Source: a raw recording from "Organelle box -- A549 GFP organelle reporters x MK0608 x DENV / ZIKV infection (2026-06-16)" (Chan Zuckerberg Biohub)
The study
Live human A549 lung adenocarcinoma cells, each well carrying one GFP organelle marker and one mCherry virus reporter, are filmed with or without dengue or Zika virus, and with MK-0608 (an inhibitor of viral genome replication) or its solvent DMSO.

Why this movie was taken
It is one of 16 fields of the Zika plus DMSO well (C4); uninfected and MK-0608 wells are the comparisons. Fields of one well may overlap and are not independent replicates. Top left: GFP-SEC61B (endoplasmic reticulum). Top right: label-free phase, one plane. Bottom left: mCherry pAL17, a ZIKV translocation sensor; from general knowledge, not the record, such sensors are anchored in the endoplasmic reticulum and enter the nucleus once cut by the viral protease. Bottom right: merge, GFP green, mCherry magenta. Four spinning-disk frames, at 0, 6, 12 and 18 h after the first; filming began a few hours after virus was added, dose not given. 0.353 µm per pixel. GFP is a maximum projection that may not span the cells' whole depth. Fluorescence has fixed contrast, gamma 0.7, and bright parts can saturate. No bleaching, drift or focus correction; cells can move, divide or detach unseen between frames.

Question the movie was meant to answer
Do the distribution of the Zika sensor, the endoplasmic reticulum marker and the cells' appearance change over 18 h in the virus-exposed, vehicle-treated well, and if so, when and in which cells?

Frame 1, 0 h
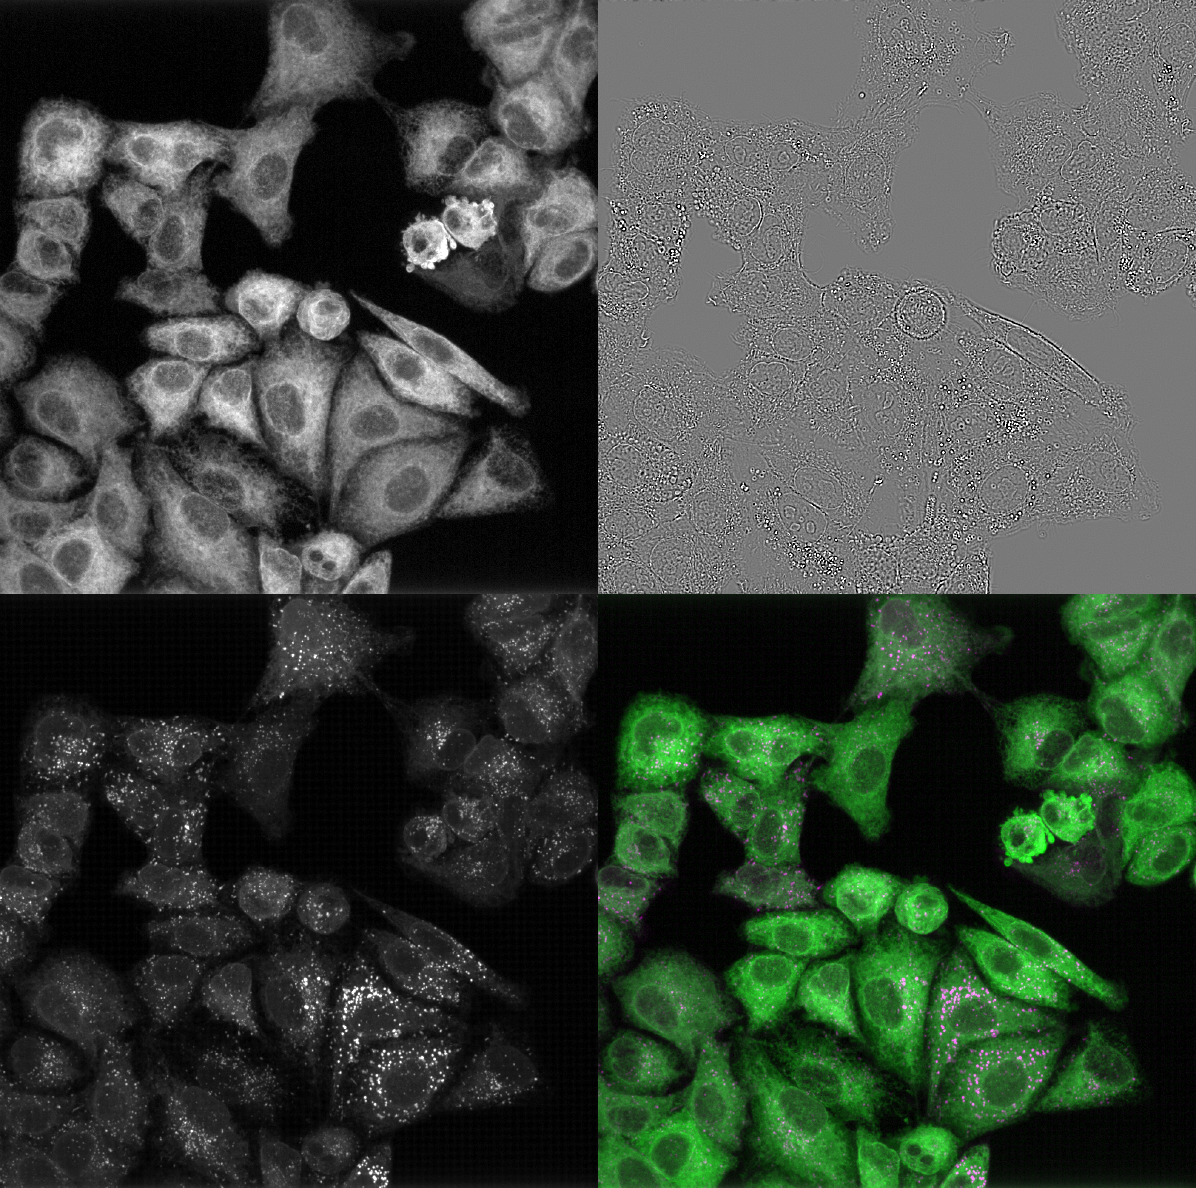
These A549 cells are epithelial-like and each carries two reporters. GFP-SEC61B, a subunit of the ER protein-translocation channel, marks the ER, which is continuous with the nuclear envelope. The Zika sensor should stay tethered to the ER until the viral NS2B-NS3 protease cuts it and frees mCherry to enter the nucleus. Flaviviruses translate and replicate their RNA on remodelled ER membranes, so one organelle is both the virus's workplace and the sensor's anchor. DMSO leaves replication uninhibited, so the movie asks whether protease activity and ER reorganisation appear, and in which cells.

At this first time point, a few hours after virus was added, no cell shows clear nuclear sensor accumulation. The sensor is faint in the cytoplasm and concentrated in puncta, most strongly in two large neighbouring cells. The puncta do not follow the ER pattern and may be lysosomes, where mCherry stays fluorescent [PMC3931630], or aggregates; uninfected wells hold them too, so they do not report infection. In most cells the ER still spreads as a fine network from a defined nuclear rim, without an obvious juxtanuclear mass. One smooth, round cell may be in or near mitosis. Two adjoining cells are rounded and blebbing with condensed ER around nuclei that are still distinct; they may be stressed, dying or just divided, and this early none of these can be attributed to Zika.

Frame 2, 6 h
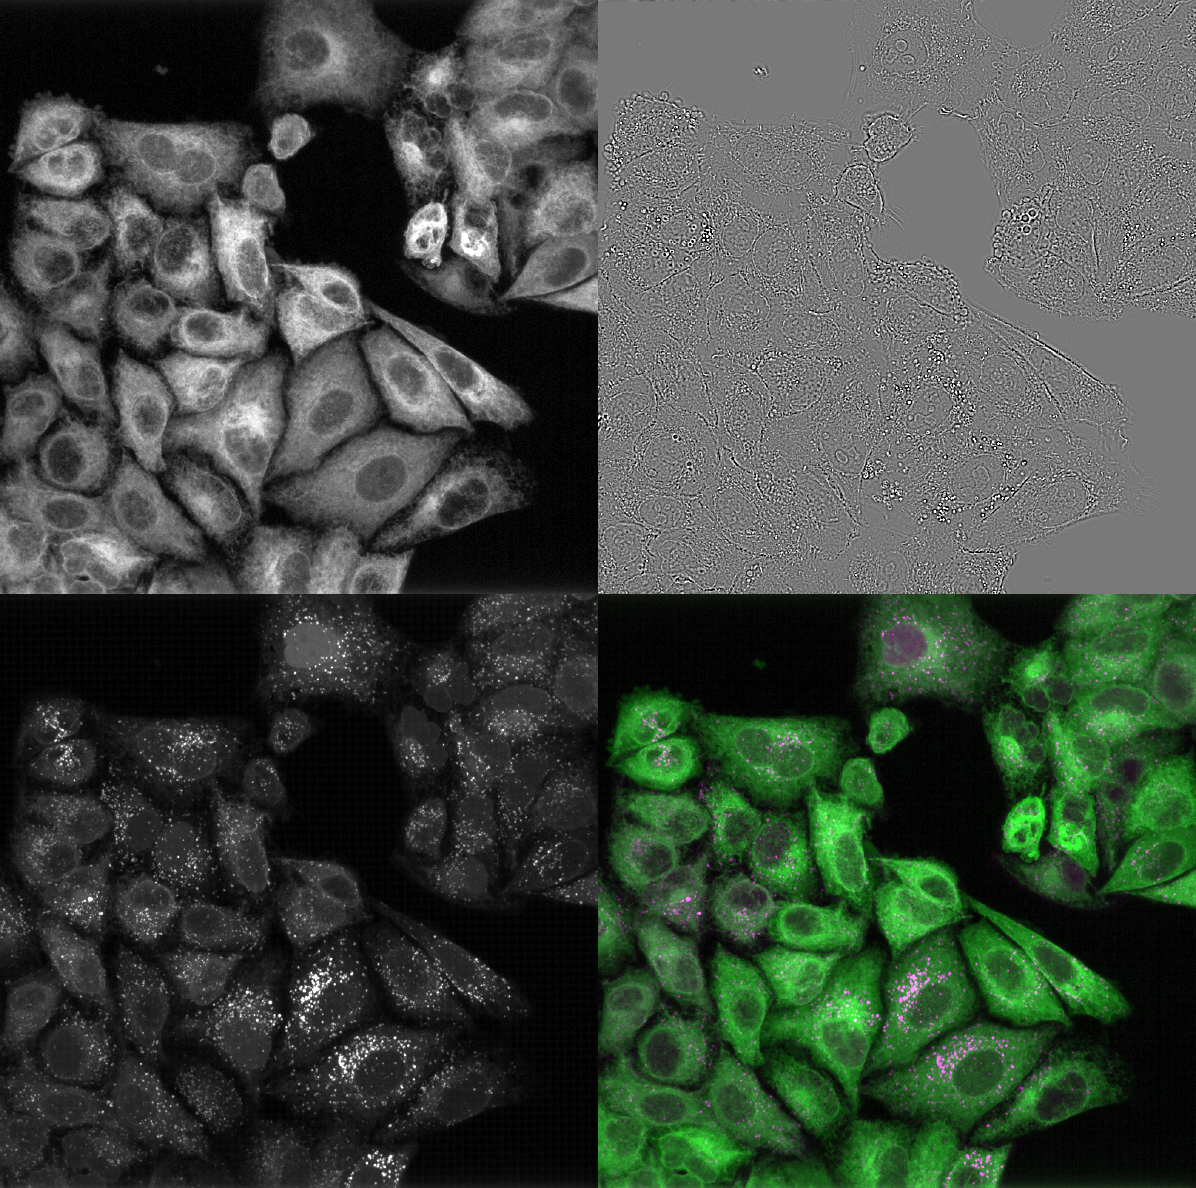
Zika protease activity has probably become detectable in a very few cells. The large cell above the gap shows it best: its nucleus, no brighter than its cytoplasm at 0 h, now fills with diffuse mCherry to about 1.6 times its earlier level and stands out from the cytoplasm, as expected if NS2B-NS3 has cut the ER tether. Its ER has also thickened beside the nucleus. A central cell with dense ER against its nucleus shows weaker, suggestive filling. Elsewhere the diffuse sensor still follows the ER about as closely as in uninfected wells at this time, so the pale nuclei in the right-hand cluster are not yet evidence of cleavage.

In that cluster, some cells now hold dense ER beside lobed or fragmented-looking nuclei. In other Zika-infected cells ER clusters merge beside the nucleus into replication compartments [PMC10754076], so the ER change could be an early sign of infection. The lobing is weaker evidence, since uninfected A549 cells in this experiment have lobed nuclei too. The two puncta-rich cells still lack clear nuclear filling, supporting puncta as a poor infection readout.

Small paired cells at the gap and upper left suggest division, though it went unseen. The two blebbing cells persist with bright, condensed ER, but one has lengthened and begun to spread, which argues against its death.

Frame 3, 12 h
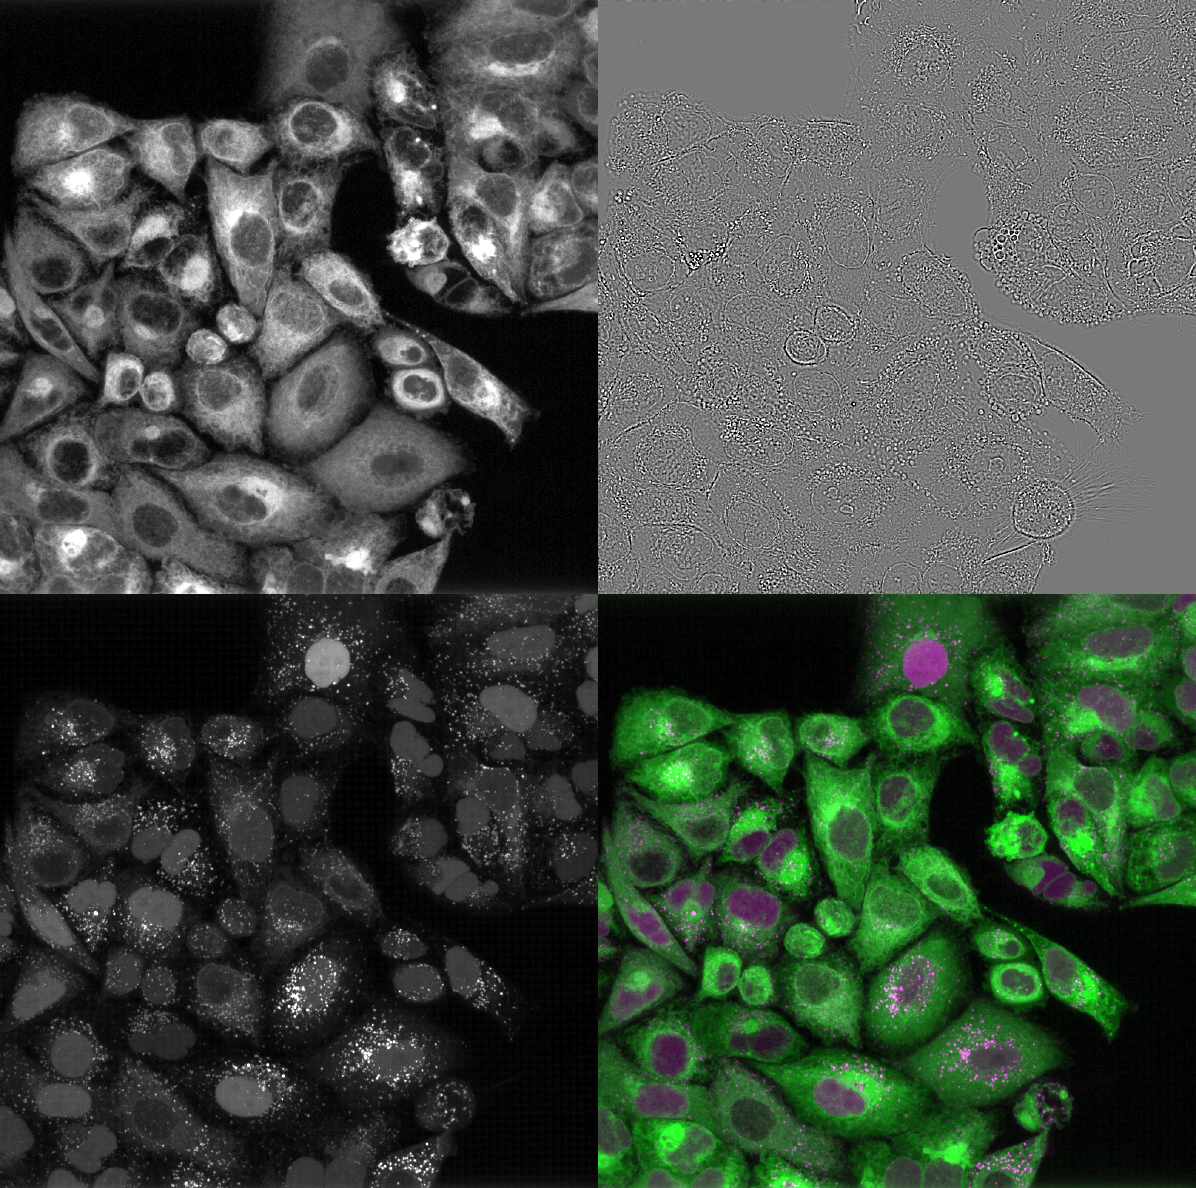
Zika protease activity has probably spread from a few cells to much of the field. The early large cell's nucleus has roughly doubled in sensor signal while its cytoplasm dimmed, and many nuclei in the right-hand cluster and lower left now stand out above their cytoplasm, as expected if cleaved sensor keeps accumulating. Uninfected wells show no such filling at this time. Nuclear sensor has risen about 2.5-fold in both puncta-rich cells. Several upper-left and central cells still lack clear filling, suggesting asynchronous infection or uninfected cells.

Over the same interval, the ER in many cells has gathered into compact masses, some pressed into indented nuclei. These are probably viral replication membranes, though ER stress could contribute; uninfected cells with the same reporters lack them. The two readouts do not always coincide: one upper-left cell has a dense mass but little nuclear sensor, while the early large cell has the brightest nucleus but no visible ER mass, although its whole ER signal has dimmed and a mass could be missed.

New small, rounded pairs suggest continuing division. A round lower-right cell with retraction fibres and patchy ER holds its sensor throughout the cell with no distinct nucleus, favouring mitosis, though dying remains possible. One blebbing cell remains condensed; its neighbour appears to have spread, and both now show nuclear sensor.

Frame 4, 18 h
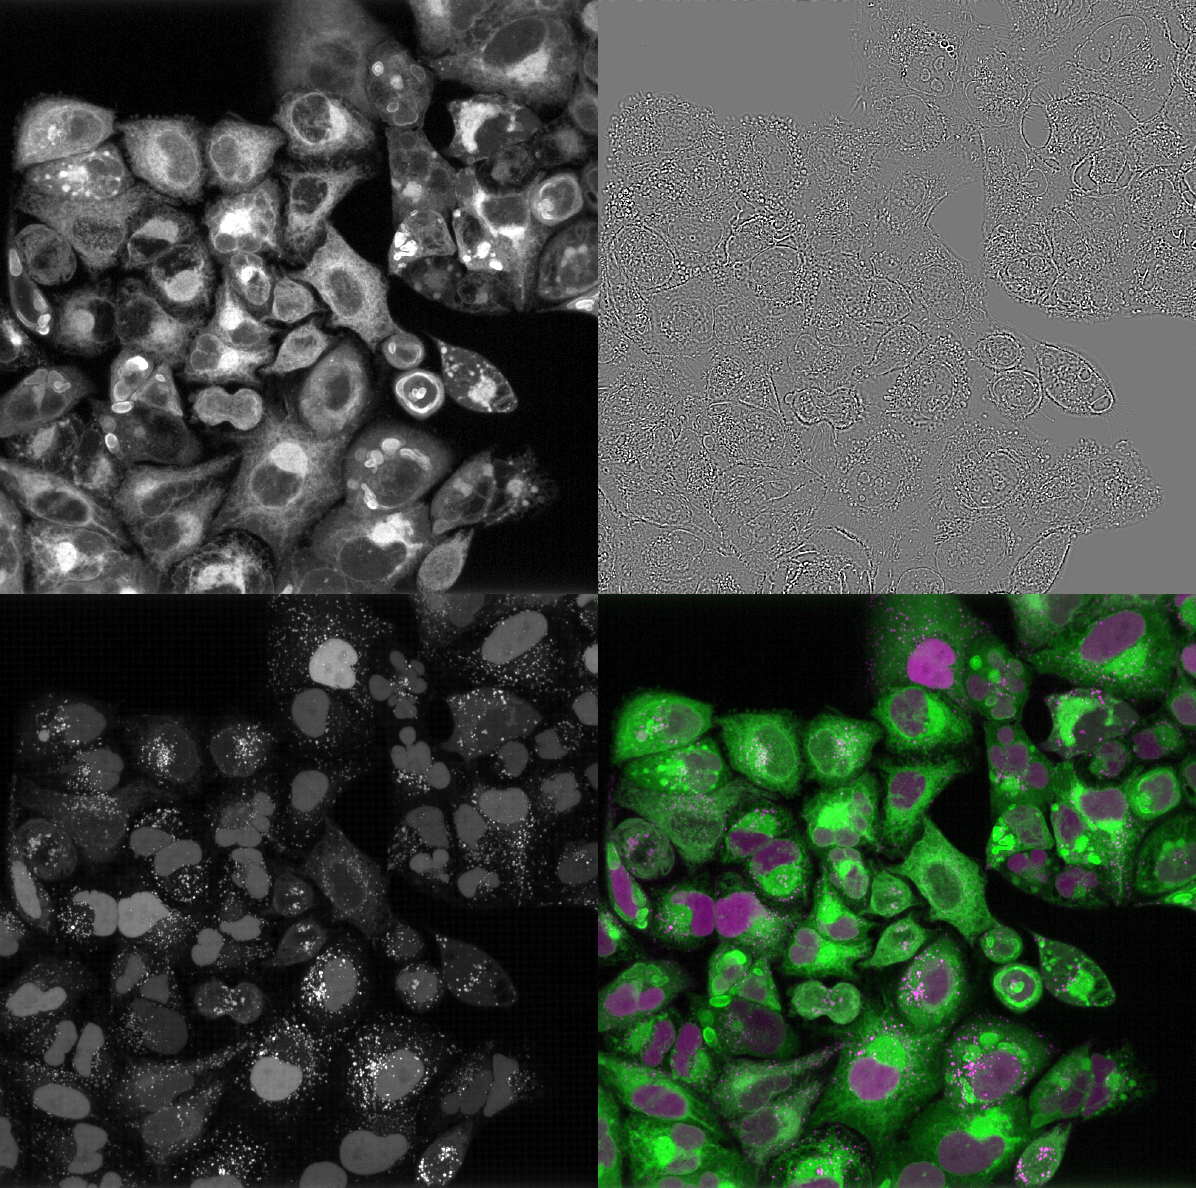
Sensor cleavage has probably continued to spread: most cells now hold nuclear mCherry, including the upper-left cell whose dense ER mass came before clear nuclear signal at 12 h, and both puncta-rich cells have brighter nuclei. Some upper-left cells and a well-spread cell beside the gap keep a finer ER network and weak nuclear sensor, so they may be uninfected or delayed.

The ER has reorganised further. Many cells hold large juxtanuclear masses beside notched or lobed nuclei, and several now contain globules, rings or folded bodies, strikingly in one puncta-rich cell. These may be viral convoluted membranes. ER-anchored reporters can also stack ER into whorls, but uninfected cells with the same reporters form none by now, so reporter expression alone is an unlikely cause; a combined effect with infection or ER stress remains possible.

In two cells the nuclear sensor pool has dispersed. The spindle-shaped cell has retracted, holds ER globules and now has sensor spread evenly where a bright nucleus stood; a right-hand cell with a huge ER mass shows the same loss. The nuclear envelope has probably opened for mitosis or ruptured, so low nuclear signal there does not mean low cleavage.

Widespread lysis is not evident, and the cells where the blebbing pair stood remain attached with sensor-filled nuclei. A dumbbell-shaped cell is probably in cytokinesis. Two nuclei, one bilobed, in spread cytoplasm where the round lower-right cell stood favour mitosis over death there.

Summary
Zika translates and copies its genome on ER membranes, where the sensor is anchored; NS2B-NS3 cleavage should release mCherry to the nucleus, so the two reporters follow protease activity and the organelle hosting it. At 0 h the cells kept a mostly fine ER network, and the sensor was faint and punctate with no clear nuclear filling. By 6 h the large cell above the gap had a filled nucleus, and some right-hand cells held dense ER beside lobed nuclei. By 12 h nuclear sensor had appeared in much of the field and compact juxtanuclear ER masses were common. By 18 h most cells had nuclear sensor, many nuclei were notched or lobed, some cells contained ER globules or rings, and two had lost their nuclear sensor pool to the cytoplasm. Cells responded asynchronously, probably reflecting different infection times or replication rates. Rounded pairs and a probable cytokinesis indicate continuing division, and widespread lysis was not evident.

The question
Yes, within this field all three readouts change. Sensor relocation is first convincing at 6 h in the large cell above the gap, spreads across the right-hand cluster and lower left by 12 h, and reaches most cells by 18 h; a few upper-left cells and the spread cell beside the gap remain weak. Across the field, diffuse sensor follows the ER as in uninfected wells until 6 h, then separates from it by 12 h. ER condensation begins in a minority at 6 h, is common at 12 h and is strongest at 18 h. Appearance changes less in phase: some cells round or retract. A second field of this well changed alike. Two uninfected DMSO fields and one uninfected MK-0608 field showed neither field-wide nuclear filling nor compact ER masses by 18 h. A virus-exposed MK-0608 field stayed near its starting state to 12 h, then showed both changes in part of its cells at 18 h. This supports a replication-dependent cause that the inhibitor delays, though only one well per condition was compared. In another A549 line, a similar reporter entered nuclei from about 8 to 9.5 h after infection [PMC5850402].

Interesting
1. ER condensation and sensor relocation are not locked together. One upper-left cell had a dense mass at 12 h before clear nuclear sensor, whereas the early large cell had the brightest nucleus without a visible mass, though its ER signal had dimmed overall. Membrane remodelling and protease output may vary independently, or reporter levels may differ. Confidence is moderate; frequent imaging followed by NS3 and dsRNA staining of the same cells would test it.

2. ER rings and folded bodies appear at 18 h, notably in a puncta-rich cell and a small round cell beside the spindle-shaped one. Uninfected cells with the same reporters lack them, so reporter expression alone is unlikely to suffice. They could be viral convoluted membranes or whorls promoted by infection and reporter together; correlative electron microscopy and infected cells lacking one or both reporters could separate these.

3. Some right-hand cells have clustered nuclear lobes by 18 h. ER masses may deform nuclei, or mitosis may have failed, but uninfected A549 cells here also have lobed nuclei, so lobing alone is not a sign of Zika. Confidence in the cause is low; DNA and lamin markers with frequent imaging would show whether lobing follows division.

4. In the spindle-shaped cell and one right-hand cell, nuclear sensor present at 12 h was spread through the cell at 18 h. Mitosis or nuclear-envelope rupture would both do this, so a single late image can undercount cells with cleaved sensor. Confidence in the dispersal is good, in its cause low; a chromatin marker would decide.

